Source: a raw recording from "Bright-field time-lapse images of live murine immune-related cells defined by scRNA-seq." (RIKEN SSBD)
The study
The depositors filmed single live mouse cells in bright field, then isolated each with an automated cell picker and assigned its type by single-cell RNA sequencing. One set covers three cell lines (T cell, leukemia, hematopoietic progenitor), apparently imaged as a mixture (inferred from the file name); another covers primary blood CD4+ T, CD8+ T and B cells.

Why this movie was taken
It is one of many recordings in a collection linking label-free appearance to sequencing-defined type, not chosen for an event, and may be uneventful. This cell was typed as the leukemia line. Greyscale transmitted light, one focal plane, Nikon Ti2-E inverted microscope, 20x objective; brightness is optical contrast and depends on focus, not a reporter. 30 frames, 1 min apart, 0 to 29 min. The field is a 32 x 32 µm crop, enlarged 4x to 0.08 µm per pixel, with fixed contrast and no averaging. The crop appears re-centred on the cell in each frame (inferred), so travel cannot be read. No treatment or control is recorded; medium, temperature and substrate are unknown.

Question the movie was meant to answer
What do the outline, surface and internal texture of a single leukemia-line cell look like over 29 min, and do they change?

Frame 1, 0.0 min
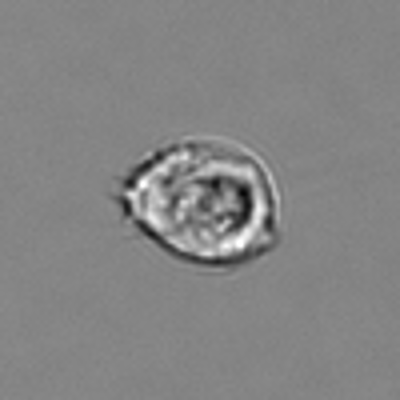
This is a single mouse leukemia-line cell, a blood-derived cell that normally lives without a tissue around it, so its shape is set from within. A thin actin-myosin cortex under the membrane pulls it toward a sphere, while local actin assembly, weak adhesion or cortex-membrane detachment push it away from one. In other leukocytes, these forces can remodel the outline within a minute or so, so 1 min sampling should catch slower shape changes but may miss single protrusions. The recording asks whether this cell holds a steady form or keeps reshaping, before sequencing gives it an identity.

At the start the cell is intact and polarised, not round: about 12 by 10 µm, it tapers to a point with faint fine projections, probably retraction fibres or filopodia, and has a smaller corner at the opposite, blunter end. Along the broad side, a smooth, thin-edged, texture-poor margin could be a bleb or a flat lamella. The mottled interior suggests organelles packed around a large nucleus, probably the rounded region nearer the blunt end, though one focal plane without a label cannot confirm it. The taper could be a trailing tail or an adhesion point; one frame cannot show which.

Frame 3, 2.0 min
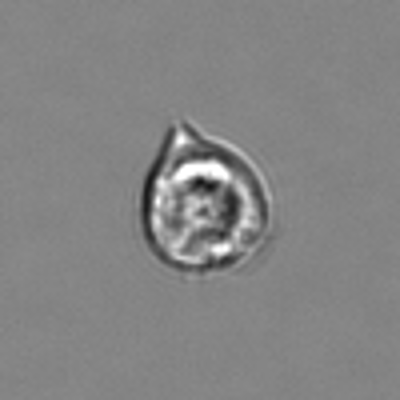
The cell is remodelling its cortex fast: it drew in its taper and rounded up to a nearly circular outline, about 11 µm across, within the first minute, then formed a new point roughly a quarter-turn around the perimeter within the second. Loss of the first point suggests that a weak attachment let go, or its actin support disassembled, and cortical tension pulled that end in. This weakens the idea of a lasting tail or anchor.

The new tip stands about 2 µm off the body with straight to slightly concave flanks, which fits membrane pushed by bundled actin or held at a small adhesion better than a pressure-driven bleb, which would be domed. Rolling of one persistent point through the optical axis remains possible, though the smooth margin stays on much the same side. The rounded, probably nuclear region now looks more distinct, with a strong crescent facing the tip; this may reflect organelle rearrangement or just a different focal level.

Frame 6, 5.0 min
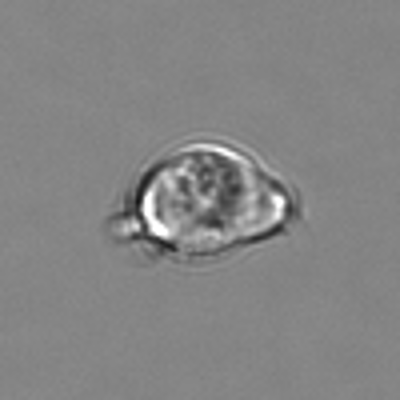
The cell passes through a round state and builds a new axis, which suggests that its polarity is short-lived and repeatedly reset. By 3 min the second point is gone and cortical tension has left a near-circle about 10 µm across. At 4 min one side carries a ragged, lobed fringe reaching about 3 µm out, more like actin-driven ruffles or a cluster of small projections than a smooth bleb.

By 5 min the fringe is no longer distinct, and the body is stretched to about 12 by 9 µm. A blunt taper now lies on the fringe's former side, and a stubby knob about 2.5 µm long at the opposite end. In migrating leukocytes, an actin-rich front with a myosin-contracted rear (uropod) looks like this, but without readable travel, calling the knob a tail is a guess; it could be a bleb, a retracting attachment or an adhering fragment.

The fringe and two-ended shape make rolling of one fixed point an insufficient explanation, though rotation may contribute. The shifting interior could reflect reorganisation, rotation or focus.

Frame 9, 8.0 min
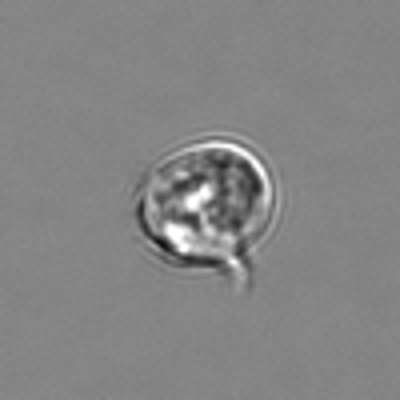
The cell gives up its stretched form and rounds up again, but keeps an appendage throughout. By 6 min the blunt taper has broadened into a rounded end and the opposite knob has become a ragged, lobed projection, which argues against a simple smooth bleb. The body then shortens from about 12 by 9 µm to roughly 10 µm across by 8 min, consistent with cortical tension pulling it in.

At 7 min a projection lies about a fifth of a turn around the perimeter, and by 8 min it is a narrow, bent stalk about 3 µm long. The probably nuclear region shifts slightly in the opposite sense, so simple in-plane turning of the whole cell does not fit. Either one appendage moved over the surface, perhaps carried by cortical flow, or a new one replaced it. The bend suggests a flexible tether or uropod-like tail, though an adherent fragment remains possible. The brighter interior patches may be organelle clusters or focus.

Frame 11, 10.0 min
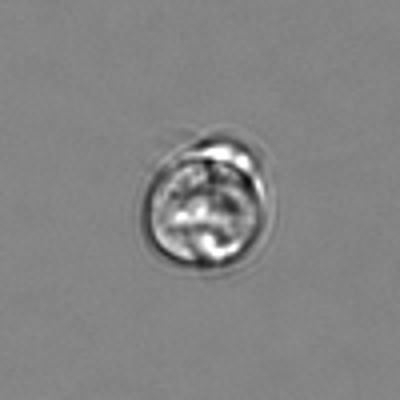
The cell keeps relocating its protrusions rather than maintaining one tail. By 9 min the bent stalk is no longer visible, and a ragged projection about 2 µm long stands roughly a quarter-turn away, while the opposite margin and overall body shape barely change. In-plane rotation of the whole cell therefore does not explain the shift; retraction and new outgrowth seem more likely, though a stalk swinging out of focus remains possible. This weakens the earlier uropod and adherent-fragment readings.

By 10 min that projection has also gone, leaving a rounded body about 9.5 µm across with a smooth cap, roughly 2 µm deep and 6 µm wide, on nearly the opposite side. A dark arc separates cap from body. In blebbing cells, pressure lifts membrane off the cortex, whose remnant can persist at the bleb base, so the cap is probably a broad bleb. A folded lamella seen edge-on could look similar. The bright patches beside the 9 min projection are rearranged too, so partial rolling may contribute.

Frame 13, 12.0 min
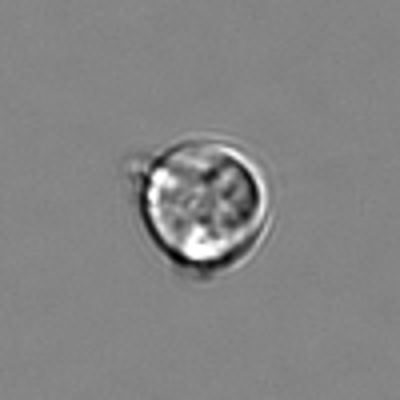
The cell builds a two-ended form and rounds up again, all within two minutes. By 11 min the smooth cap is gone, as expected of a bleb re-covered by cortex and pulled in, though a flattened fold could vanish as fast. A lobed, granular knob about 3 µm long stands on a side that was smooth a minute before, with a broad pointed corner nearly opposite. This resembles the 5 min shape, so the cell seems to polarise repeatedly without stabilising an axis. The ragged texture suggests actin-rich folds or clustered small protrusions rather than a single bleb.

By 12 min cortical tension has probably drawn both ends in, leaving a body about 10 µm across. A small nub near the knob's former base may be its remnant; a ragged projection about 1.5 µm long, beside the lost corner, is probably new. Bright patches beneath both could be gathered organelles or a focus change.

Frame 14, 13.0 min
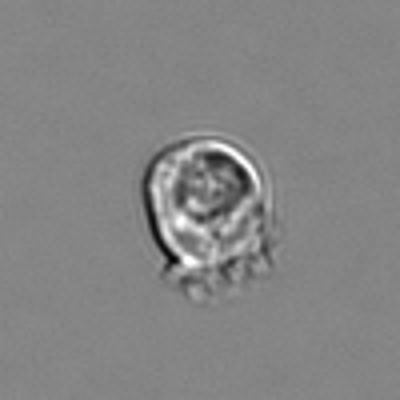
The cell breaks symmetry again within a minute, this time with a broad, many-lobed fringe along one side rather than a single knob. The fringe spans about 9 µm and reaches 2 to 3 µm out as separate ragged lobes and short spikes, which fits actin-driven ruffles and small protrusions, as at 4 min, better than one pressure-driven bleb. It occupies the face that carried the small nub at 12 min, so that nub may have been an early outgrowth rather than only a remnant of the 11 min knob. The other ragged projection has gone, and the opposite margin stays smooth.

Inside, a rounded, probably nuclear region about 6 µm across now stands out away from the fringe, with mottled cytoplasm between them. Such an arrangement suggests front-rear polarity, but whether the fringe leads or trails cannot be read. The strong patches at the edge have faded, which could reflect organelle dispersal, rolling or a focus change.

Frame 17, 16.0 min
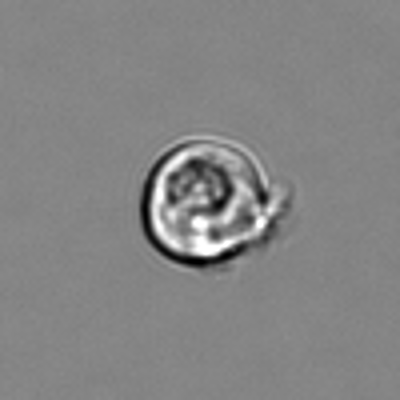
The cell dismantles its broad fringe and rebuilds a ragged end on the same side, so its polarity may outlast individual protrusions. At 14 min it is nearly round, about 10.5 µm across, with a shallow, smooth cap opposite the lost fringe. Contraction of the fringe side could have pushed fluid into a small bleb there, though a membrane fold is possible. By 15 min the cap has gone and the body tapers to a blunt, ragged end on the former fringe side.

By 16 min that taper has rounded up, and a frayed projection about 2 µm long stands roughly a fifth of a turn around. The probably nuclear region has shifted the same way but less far, by about 40 to 50 degrees against nearly 80 for the protrusion. Unlike at 8 and 10 min, partial rotation of the whole cell could therefore explain some of the move, but retraction at one site and outgrowth at the next seem needed for the rest. The probably nuclear region still lies broadly opposite the ragged end, as at 13 min, which strengthens the case for polarity, although front and rear remain unknown.

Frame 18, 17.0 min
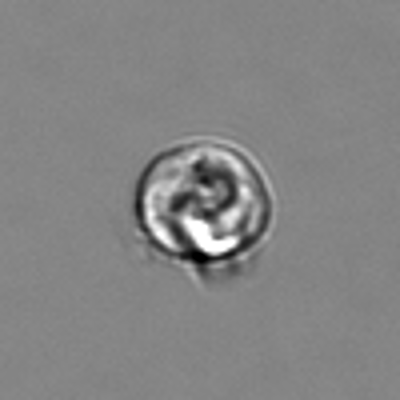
The cell swaps its frayed projection for a thinner one about a fifth to a quarter of a turn around the perimeter, while the body stays nearly round at about 10 to 11 µm. The old site is smooth by 17 min. The new extension is a faint veil reaching about 2 µm out, with one straight, spike-like edge, which fits a thin actin-rich sheet or ruffle with a bundled margin better than a domed bleb.

The probably nuclear region shifts in the same sense and by a similar angle, back toward its 15 min position, and still lies roughly opposite the protrusion. The cell may therefore be rocking back, carrying its axis with it. However, a faint irregularity already lay near the new site at 16 min, so local outgrowth there while the old projection retracted is equally plausible.

Inside, the nuclear outline is now broken, and a stronger bright patch sits beneath the veil's base. Organelles may have gathered there, but rolling or refocusing, also suggested by the weaker rim, could produce both changes.

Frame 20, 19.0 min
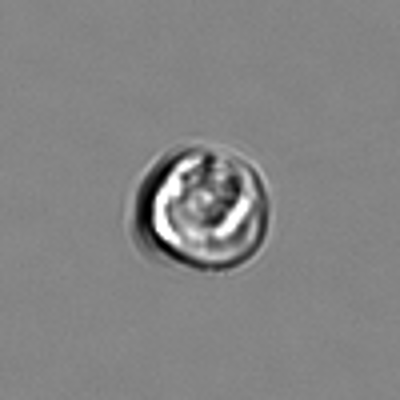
The cell pulls in its veil within a minute and returns to a near-sphere, then stays mostly compact, so this interval is dominated by cortical tension rather than long outgrowth. By 18 min the veil and its straight spike are gone and the body is about 10 µm across. The mottled, probably nuclear region stays toward the side opposite the lost veil, so the loss fits retraction better than in-plane rotation, although the veil could have tipped out of focus.

A smooth crescent beside the veil's former base is bounded by an inner arc at 18 min. By 19 min a similar one lies about a quarter-turn away. These could be successive shallow blebs, as suggested at 10 min, or clear peripheral cytoplasm seen at changing tilt.

At 19 min the flank near the first crescent has a much stronger edge with a faint margin about 1 µm beyond it, possibly a new fold or sheet outside the focal plane. That reading is weak, because edges facing this way look darker in much of the recording and in other cells of the collection, so uneven lighting with a small tilt or refocus could also strengthen one flank.

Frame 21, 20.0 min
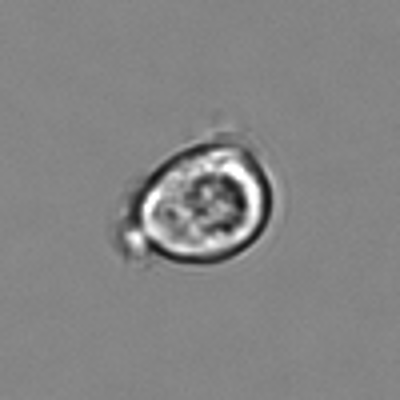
The cell breaks its compact form within a minute and becomes two-ended again, with an egg-shaped body about 11 by 9 µm. A small, ragged knob reaching about 2 µm out stands at the narrower end, on the flank that had the strong edge and faint margin at 19 min. That margin may have been an early fold or projection outside the focal plane, which has since grown or tipped into view. The link is uncertain, because the interior is rearranged enough that the cell could also have turned between frames.

The mottled, probably nuclear region, about 5 µm across, lies toward the broad end opposite the knob. This repeats the arrangement of 13 and 16 min and supports recurring polarity, though not which end leads. A faint veil about 1 µm high beside a blunt corner of the broad end suggests that weak actin-driven outgrowth also occurs away from the knob.

The inner arc and smooth crescent have gone, consistent with cortex re-forming under a shallow bleb and pulling it in. However, the rim is now strong nearly all round, so tilt or refocusing could also have removed them.

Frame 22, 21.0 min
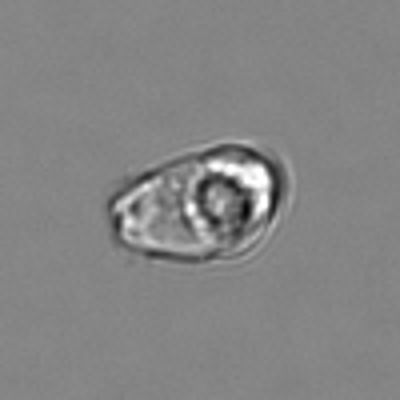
The cell now lengthens along the axis it already had instead of resetting it. Its body goes from about 11 by 9 µm to a pear about 14 by 9 µm, the longest form so far. The ragged knob is gone and a blunt, tapered half occupies its side, so the body probably extended around the knob and absorbed it, although the knob could simply have retracted.

The probably nuclear region, now a sharper ring about 5 µm across, stays in the broad end. A band crosses the cell beside it, and slight shoulders on both flanks mark the same level, as if a cortical constriction separated nucleus from cytoplasm. That is a guess; an organelle boundary could look similar. The tapered half has fine texture and a weaker rim, suggesting thinner cytoplasm, and a tilted long cell tipping into the focal plane could account for part of the lengthening.

In other lymphoid cells this "hand-mirror" form accompanies motility, but travel is unreadable here. A thin, double-edged margin at the broad end could be a shallow bleb or a fold.

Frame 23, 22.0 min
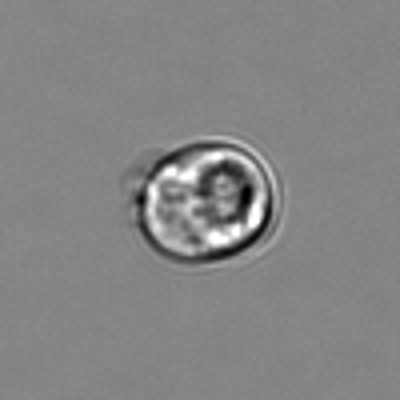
The cell collapses its long hand-mirror form within a minute, shortening from about 14 by 9 µm to a near-sphere of about 10.5 by 9.5 µm, probably because cortical contraction overcame whatever extended the tapered half. The probably nuclear ring stays off-centre, still about 5 µm across and on the side of the former broad end. Tipping of the long cell fully on end would tend to bring the ring over the tapered half, so real retraction is the better reading, although some tilt remains possible.

On the side of the lost taper, a very faint veil extends 1 to 1.5 µm beyond the rim beside a small dense spot. It may be membrane left by retraction or a new ruffle outside the focal plane. Polarity therefore seems to persist through rounding.

The crossing band and shoulders have gone, so any constriction at 21 min was transient. The double-edged fold at the broad end is no longer distinct, and bright patches have rearranged around the ring, perhaps through organelle movement, partial rolling or refocusing.

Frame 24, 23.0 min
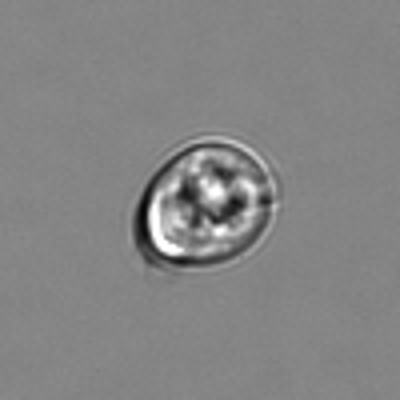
The cell stays compact for a second minute but reorganises its edge, so cortical tension still holds the body near 11 by 9.5 µm while the cortex remodels locally. The faint veil and dense spot left at the collapsed taper are gone. About an eighth of a turn away, still broadly on that side, the margin is now a thick, strong-edged crescent with a very faint corner beyond it. A similar edge at 19 min preceded a ragged knob, so this may be another fold or ruffle beginning outside the focal plane, although tilt of the cell could also thicken the edge on one side.

Nearly opposite, a small dark notch with a tiny bright nub interrupts the thin rim; it could be a new short projection, or the old spot carried round by rolling.

The probably nuclear ring has broken into patches around a bright centre and lies closer to mid-cell. Rolling or a focal shift explains this more simply than nuclear reshaping, and leaves the front-rear axis less clear than at 22 min.

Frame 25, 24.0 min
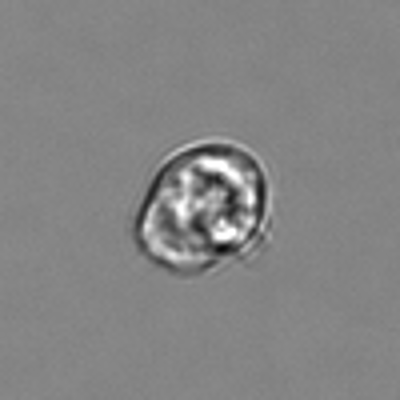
The cell turns its thick-edged side into a broad, blunt lobe within a minute, so it changes shape locally while overall length and size stay nearly the same, at about 11.5 by 9 µm. The strong crescent seen at 23 min has given way to a weaker, thinner rim around textured cytoplasm. A fold unrolling or tipping into focus would look like this, but the ragged knob suggested by that edge has not formed.

A smooth, low-contrast bulge about 2 to 3 µm wide now interrupts the lobe's rim, probably a shallow bleb, although an out-of-focus fold is possible. Beside it, where lobe meets body, the outline dips next to a dense spot, and faint double lines lie up to about 1 µm outside the rim, perhaps thin membrane folds. The earlier notch and nub have gone; rolling could have carried them toward this site.

Dark and bright arcs again outline a probably nuclear region away from the lobe, restoring the recurring polarity that was unclear at 23 min, though rolling or refocusing may contribute.

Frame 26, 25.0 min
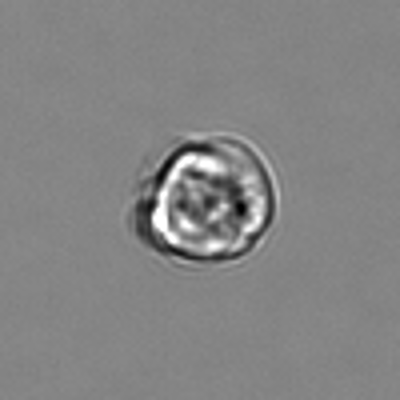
The cell rounds up again within a minute, shortening from about 11.5 by 9 µm to a body about 10 µm across with little change in projected area, but leaves a low, uneven projection on the flank near the former lobe. Cortical tension probably pulled the lobe in while surplus membrane folded, or local actin assembly built a new ruffle. The projection reaches about 1.5 to 2 µm out over a base of about 4 µm, with fainter folds beside it, which fits a ruffle better than a domed bleb. The smooth bulge and double lines seen at 24 min are gone.

Roughly opposite, a smooth crescent up to about 2 µm deep lies outside a strong edge that curves into the cell. As at 10 and 14 min, contraction may have driven fluid into a shallow bleb there, though clear peripheral cytoplasm or tilt could look similar.

The probably nuclear region now appears nearly central, so the recurring nuclear offset is less clear; rolling or refocusing may explain this.

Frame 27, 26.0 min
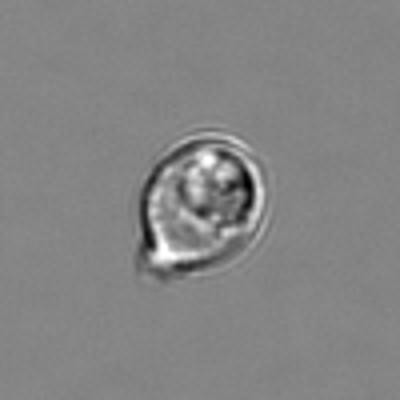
The cell turns its ruffled flank into a single tapered end within a minute, becoming a teardrop of about 12 by 10 µm. The new point lies only about a twelfth of a turn from the low projection seen at 25 min, with a faint, frayed fringe reaching 1 to 1.5 µm beyond it. The ruffle therefore probably gathered into a narrower protrusion, or membrane was held at a small adhesion there as cortical tension rounded the rest.

A mottled, probably nuclear region about 6 µm across again stands out at the broad end, with smoother cytoplasm filling the taper. This restores the recurring nucleus-opposite-protrusion arrangement that looked doubtful at 25 min, though still without showing which end leads; tilt or focus may have sharpened it.

The smooth crescent is gone from its former site, and a similar one lies about a quarter-turn away. It shifts in the opposite sense to the projection, so simple in-plane rotation does not fit. One shallow bleb may have retracted while another formed, although clear peripheral cytoplasm remains possible.

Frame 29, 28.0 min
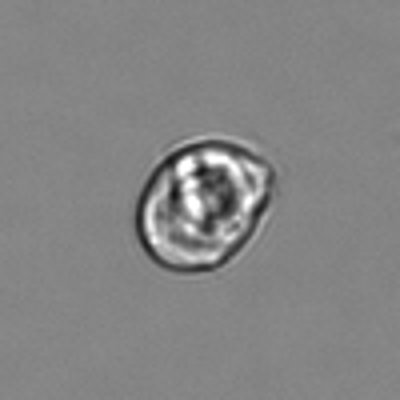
The cell switches its protruding side almost end to end in two minutes, building a new corner before the old point has fully gone. At 27 min the body is an oval of about 12 by 9 µm. The 26 min taper has shrunk to a small stalked knob 1.5 to 2 µm long, beside a faint veil with a spike-like edge, probably thin actin-supported membrane. Nearly opposite, a small dense spot with a faint fringe interrupts the rim.

By 28 min the knob and veil are gone, leaving a smooth, rounded end, and a blunt corner occupies the site of the fringe. Because both sites were active at 27 min, turning of a single point does not explain the switch; retraction at one end and outgrowth at the other fits better.

The probably nuclear region still lies somewhat toward the corner's side, so the recurring nucleus-opposite-protrusion arrangement fails here, and protrusion seems only loosely tied to nuclear position. The strong, continuous rim suggests a focus or tilt change, which may also explain the rearranged bright patches.

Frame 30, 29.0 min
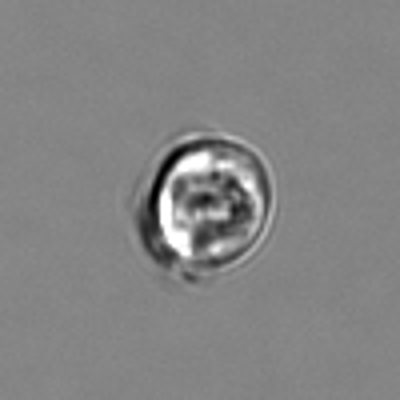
The cell switches its protruding side back within a minute, so the 28 min corner did not establish a lasting new axis. Cortical tension has probably drawn that corner in, leaving a body about 10 µm across. Nearly opposite, the end that was smooth at 28 min carries a low, dark flap about 1.5 to 2 µm high, with a separate dense spot at its edge. Its uneven, layered margin fits an actin-rich ruffle or folded membrane better than a domed bleb. The intense rim and bright crescent beneath it may reflect a thick or tilted edge, so tipping could exaggerate the change.

This restores a side the cell has favoured: from 20 to 27 min its knobs, taper and ruffles all stood within about a fifth of a turn of one another, whereas before 18 min they were scattered round the perimeter. Polarity thus became steadier while each protrusion still came and went within a minute or two. The mottled, probably nuclear region again lies somewhat away from the protrusion, so that arrangement recurs but is not fixed.

Over 29 min the cell stays intact and shows no division. Such active cortical remodelling argues against a passive sphere, but cannot show whether the cell migrates; in some mantle-cell lymphoma lines, vigorous protrusion leaves cells oscillating on the spot [PMC9763939].

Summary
A blood-derived cell, which normally lives in suspension, sets its shape from within: cortical actin-myosin tension rounds it, while local actin assembly, membrane folding and cortex detachment distort it. Molecules are inferred here, since nothing was labelled. The cell starts tapered (0 min), rounds within a minute, and then alternates between compact bodies about 10 µm across (3, 8, 12, 18, 25, 29 min) and two-ended or tapered ones (5, 11, 20, 26 min). It peaks at 21 min as a pear about 14 by 9 µm that collapses by 22 min. Ragged knobs, veils and lobed fringes (4, 13, 17 min), probably actin-rich, rarely last more than a minute or two. Smooth caps or crescents (10, 14, 25 min) may be shallow blebs. Early on, protrusions appear all round the perimeter; from 20 to 27 min they keep to one side, within about a fifth of a turn. That side is lost at 28 min and regained at 29 min. The cell stays intact and does not divide.

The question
The movie answers this partly. The outline clearly changes: it is tapered at 0 min, near-round at 12 min, pear-shaped at 21 min, blunt-lobed at 24 min and rounded with a flap at 29 min. The surface also changes, with smooth margins coexisting with short-lived ragged projections (4, 13, 20, 29 min). The interior is mottled throughout, often with a rounded region about 5 to 6 µm across, probably the nucleus. That is small for a lymphoid blast, as lymphocytes are known for a high nucleus-to-cytoplasm ratio [PMC9763939], so the identity needs a label. Whether organelles truly move is not answered: rolling and focus change the same contrast (19, 23, 29 min), and edges facing one fixed direction look brighter here and in some other cells of the collection, probably from uneven lighting. Three other leukemia-line cells, one T-line cell and one progenitor-line cell in the collection also reshape, so remodelling is not special to this cell or line. The other three leukemia-line cells were larger, about 14 to 17 µm across against about 11 µm here by the same measure including the optical halo, so this cell may not be typical of its line.

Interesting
1. Protrusions often lie opposite the probable nucleus (13, 16, 20, 22, 26 min), with an exception at 28 min. The later cases share one stable axis, so they are not independent repeats. An internal polarity axis may outlast individual protrusions. Confidence is moderate that one side was favoured from 20 to 27 min, low that the nucleus marks the axis, because rolling and uneven lighting can mimic the offset. Test: a DNA dye, a centrosome marker and an F-actin reporter in fast 3D imaging.

2. The cell extends into a hand-mirror form and collapses within a minute (21 to 22 min), with a possible constriction beside the nucleus. This could be a contractile pulse or an abortive attempt at migration. Confidence is high that the shape changed, low on the mechanism. Test: myosin light-chain imaging, myosin or ROCK inhibition, and uncropped tracking on adhesive and non-adhesive surfaces.

3. Smooth crescents appear opposite a contracting or ruffled side (14, 25 min), so contraction may drive fluid into distant blebs. Blebs grow over tens of seconds [PMC9337749], fast enough to come and go between frames. Confidence is low; clear peripheral cytoplasm or tilt could look the same, and both lie on the side where lighting brightens edges. Test: membrane and cortex markers at second-scale intervals, looking for membrane detachment before actin returns.

